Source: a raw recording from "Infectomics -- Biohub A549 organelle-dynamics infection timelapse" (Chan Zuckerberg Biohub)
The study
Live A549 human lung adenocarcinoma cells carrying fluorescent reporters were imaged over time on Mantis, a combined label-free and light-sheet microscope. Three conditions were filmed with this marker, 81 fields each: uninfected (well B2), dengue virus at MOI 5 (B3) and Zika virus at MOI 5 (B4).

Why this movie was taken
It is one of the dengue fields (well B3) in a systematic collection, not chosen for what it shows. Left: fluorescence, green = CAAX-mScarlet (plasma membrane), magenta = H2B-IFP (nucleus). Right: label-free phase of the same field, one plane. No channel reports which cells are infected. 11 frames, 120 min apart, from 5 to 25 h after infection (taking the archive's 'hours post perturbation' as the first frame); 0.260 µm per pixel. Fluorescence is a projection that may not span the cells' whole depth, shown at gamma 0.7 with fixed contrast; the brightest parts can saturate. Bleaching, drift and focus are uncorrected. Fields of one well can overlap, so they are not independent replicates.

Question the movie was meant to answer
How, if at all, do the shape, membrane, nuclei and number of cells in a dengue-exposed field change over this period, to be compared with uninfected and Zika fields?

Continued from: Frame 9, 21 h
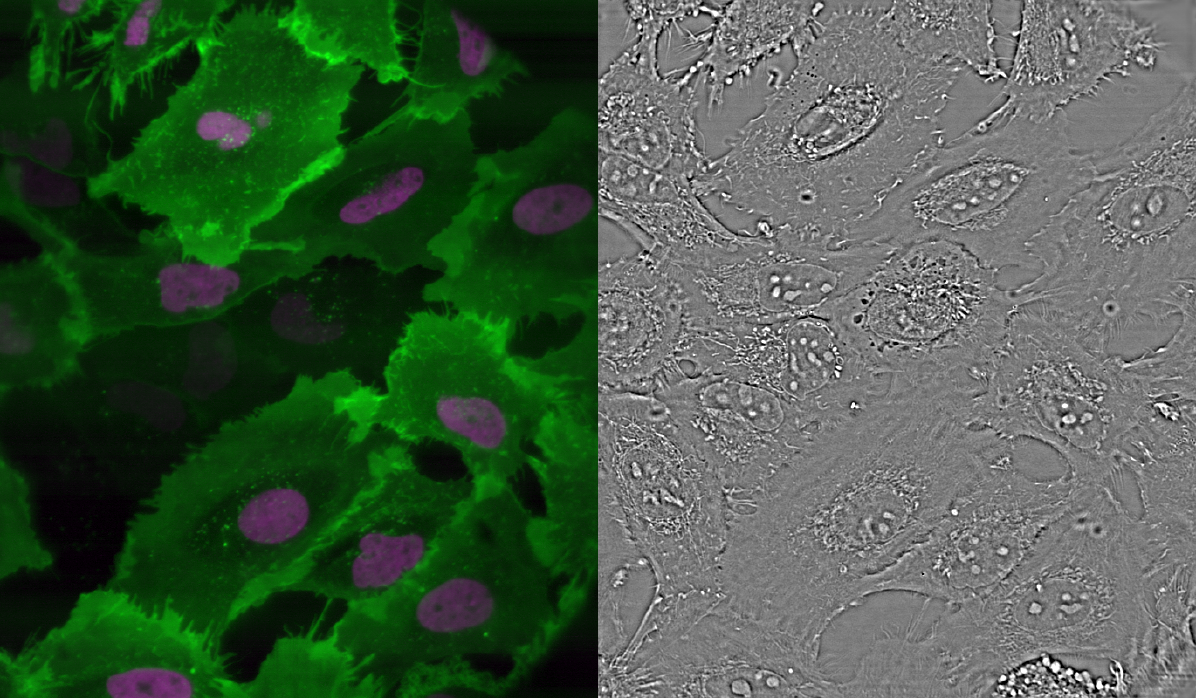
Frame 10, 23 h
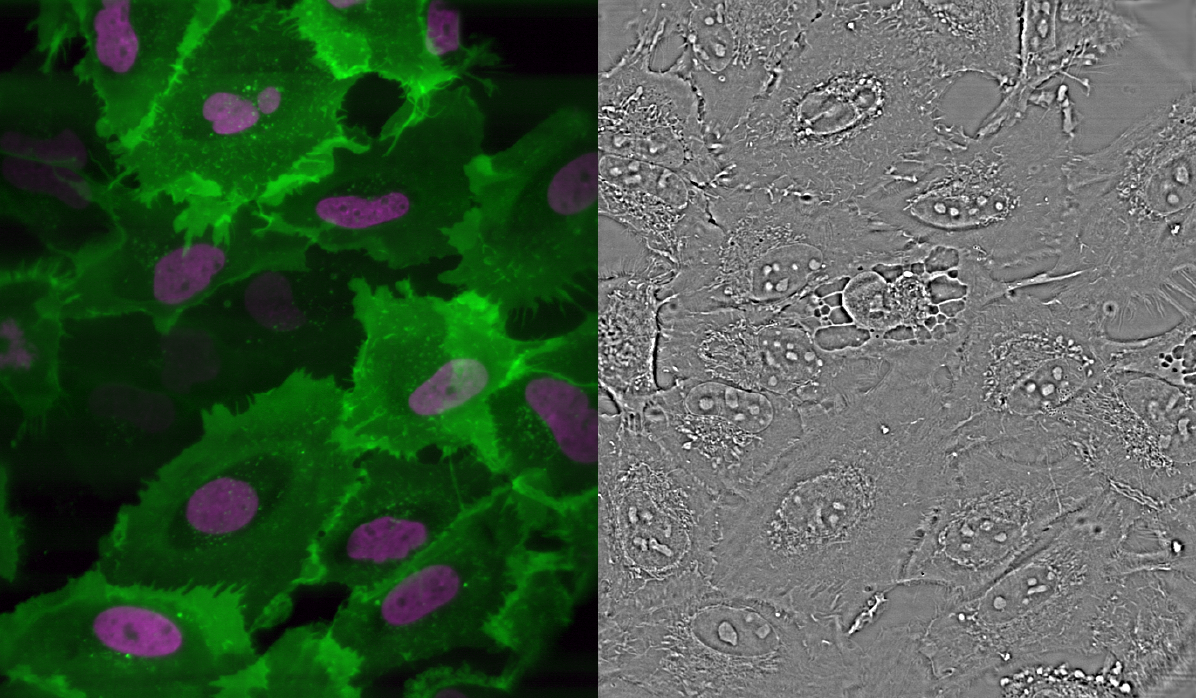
The puncta-rich cell has become strongly vacuolated, the most marked organelle change so far in this field. Phase shows large, clear, tightly packed compartments flanking its nucleus, where at 21 h there were coarse granules and a few small dark vesicles, so organelles probably swelled or fused within two hours. Its CAAX puncta are sparser and no longer fill the nuclear hollow. Its H2B remains dim and uncondensed and the cell is still attached, so this is not apoptosis as yet. Similar vacuoles appear in a cell cut off at the right edge. Swollen ER, endolysosomes or macropinosomes could each look like this. Other work finds ER-derived vacuoles in Zika-infected cells (PMC6971992). In the companion fields, vacuolated cells appear by 19 h with Zika but none was seen in three uninfected fields, so a viral cause is plausible; nothing here shows that this cell is infected.

Neighbours keep migrating and have nearly closed the gap below the bright, spiky-edged cell. The probable daughter's nucleus is again a smooth oval and the lower-right nucleus is less lobed, supporting reversible deformation. In the multilobed cell, the smallest of the nuclear bodies, faint at 21 h, is distinct again.

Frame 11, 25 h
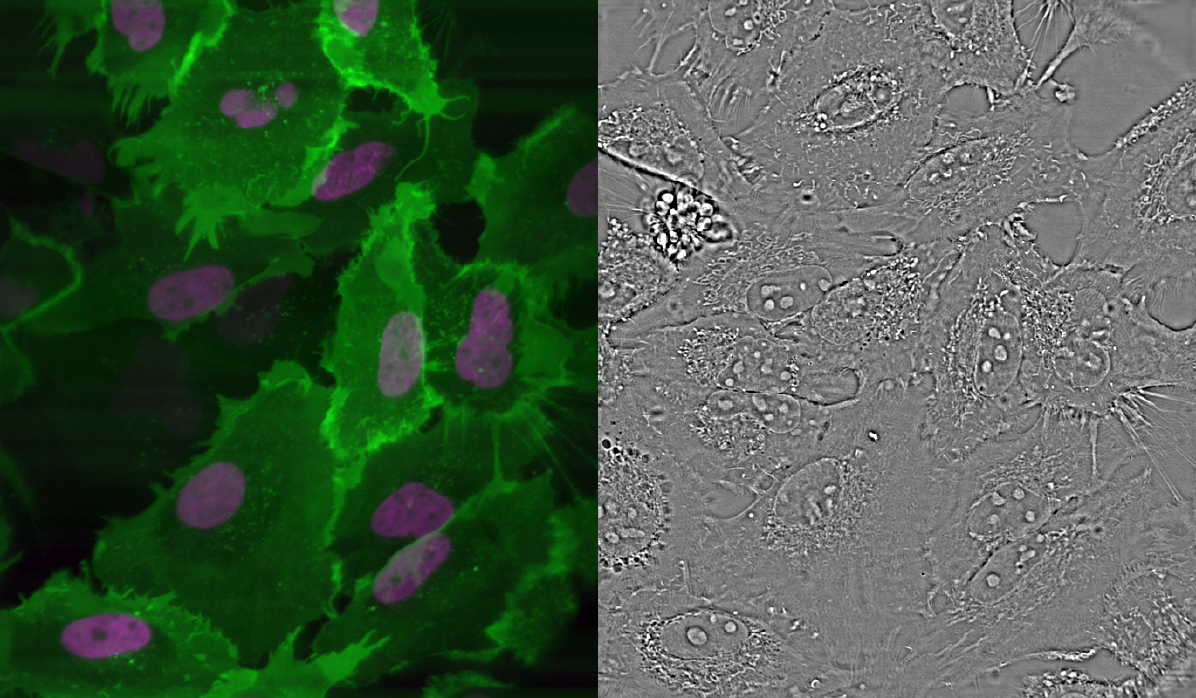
The vacuolated cell has apparently recovered: its large clear compartments are gone, leaving granules around a dim, uncondensed nucleus in a cell still attached. So the swelling at 23 h was transient, weakening any reading of it as a step toward death. Macropinosomes or endolysosomes that shrank by recycling membrane and losing fluid could do this. Lasting ER damage seems less likely, and the link to dengue remains unproven. Meanwhile another cell at the left edge has acquired a rim of dark, rounded vesicles that it lacked at 23 h.

A different cell has very probably died. Near the left edge two dim cells lay together, each with an oval nucleus; now one survives beside a tight cluster of refractile, rounded bodies. Within the cluster, faint H2B is condensed into a dense body of about 20 µm², against roughly 170 µm² for the surviving neighbour's nucleus. Chromatin condensation with blebbing fits apoptosis and makes drifting debris unlikely. One such event does not implicate virus.

Elsewhere migration continues. The bright, spiky-edged cell has elongated, and a right-edge neighbour has crawled inward, trailing long retraction fibres, its nucleus deeply indented. The multilobed nucleus again shows three uncondensed bodies around CAAX puncta, still in a well-spread cell.

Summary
A549 cells hold the substrate by adhesions, push out actin-driven protrusions, and release their adhesions to crawl or divide. CAAX-mScarlet follows these membrane changes and H2B-IFP the chromatin. At 5 h a compact, unlabelled pair had probably just divided, and it respread by 7 h. From 5 to 9 h the cells migrated, formed and lost ruffles, and closed gaps. At 11 h one rounded up with condensed chromatin, anchored by retraction fibres. By 13 h probable daughters had spread and a second pair was finishing division. Two further divisions probably occurred between 15 and 17 h, one in a dim cell, though two-hour gaps leave lineages inferred. From 17 to 21 h gaps opened and closed as cells respread, and nuclear notches came and went, fitting reversible deformation. A dim, puncta-rich cell gained small vesicles at 21 h, was strongly vacuolated at 23 h, and had apparently recovered by 25 h. At 25 h a blebbed cluster near the left edge held condensed H2B, so one cell there very probably died. A cell cut off at the lower edge blebbed from 5 to 25 h beside an uncondensed nucleus.

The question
The movie answers this partly, because no marker shows which cells are infected. Most cells stayed attached and motile, with ruffles and retraction fibres throughout (5, 11, 25 h). Nuclei varied in outline, and outside mitosis only the dying cell's H2B clearly condensed (25 h). Cells or their processes occupied about 84% of the field at 5 h and 98% at 25 h; three uninfected fields also filled in. Detectable H2B nuclei rose from about 12 to 18 by 13 h, then held at 16 to 18. Uninfected fields gained more by 25 h (22 to 30, 18 to 26, 11 to 19), while another dengue field (15 to 16) and a Zika field (14 to 16) gained little. That fits slower net growth after exposure, but starting density, migration and fading labels confound so few fields. Vacuolated cells appeared in both dengue fields and the Zika field and in none of the uninfected ones, the most suggestive difference. Blebbed, refractile cells are less specific, since an uninfected field also showed one. No widespread cytopathic effect appears here by 25 h, which does not exclude infection.

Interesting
1. Vacuolation was apparently reversible: large compartments at 23 h were gone at 25 h, when a left-edge cell gained a rim of dark vesicles. In the Zika field a vacuolated cell stayed so from 19 to 25 h. This could be macropinocytosis, endolysosomal swelling or ER stress. I am fairly sure of the change, unsure of its cause. Image every few minutes with dextran, LAMP1 and ER markers, then stain for dengue NS3 or dsRNA.

2. The multilobed cell kept several uncondensed nuclear bodies from 5 to 25 h without visibly dividing. It may be arrested after a failed division, or simply cycling slowly. Its persistence is likely; arrest is a guess. Use 3D imaging, lamin staining, p21 and a FUCCI reporter.

3. The lower-edge cell kept CAAX-bounded blebs for at least 20 h while its nucleus stayed smooth, unlike the 25 h death with condensed H2B. It may blebs from high cortical tension or weak membrane-cortex attachment, and could be stressed yet alive. Survival is probable, the cause a guess. Image a centred blebbing cell every minute with an actin reporter, a caspase-3 sensor and a membrane-impermeant dye.

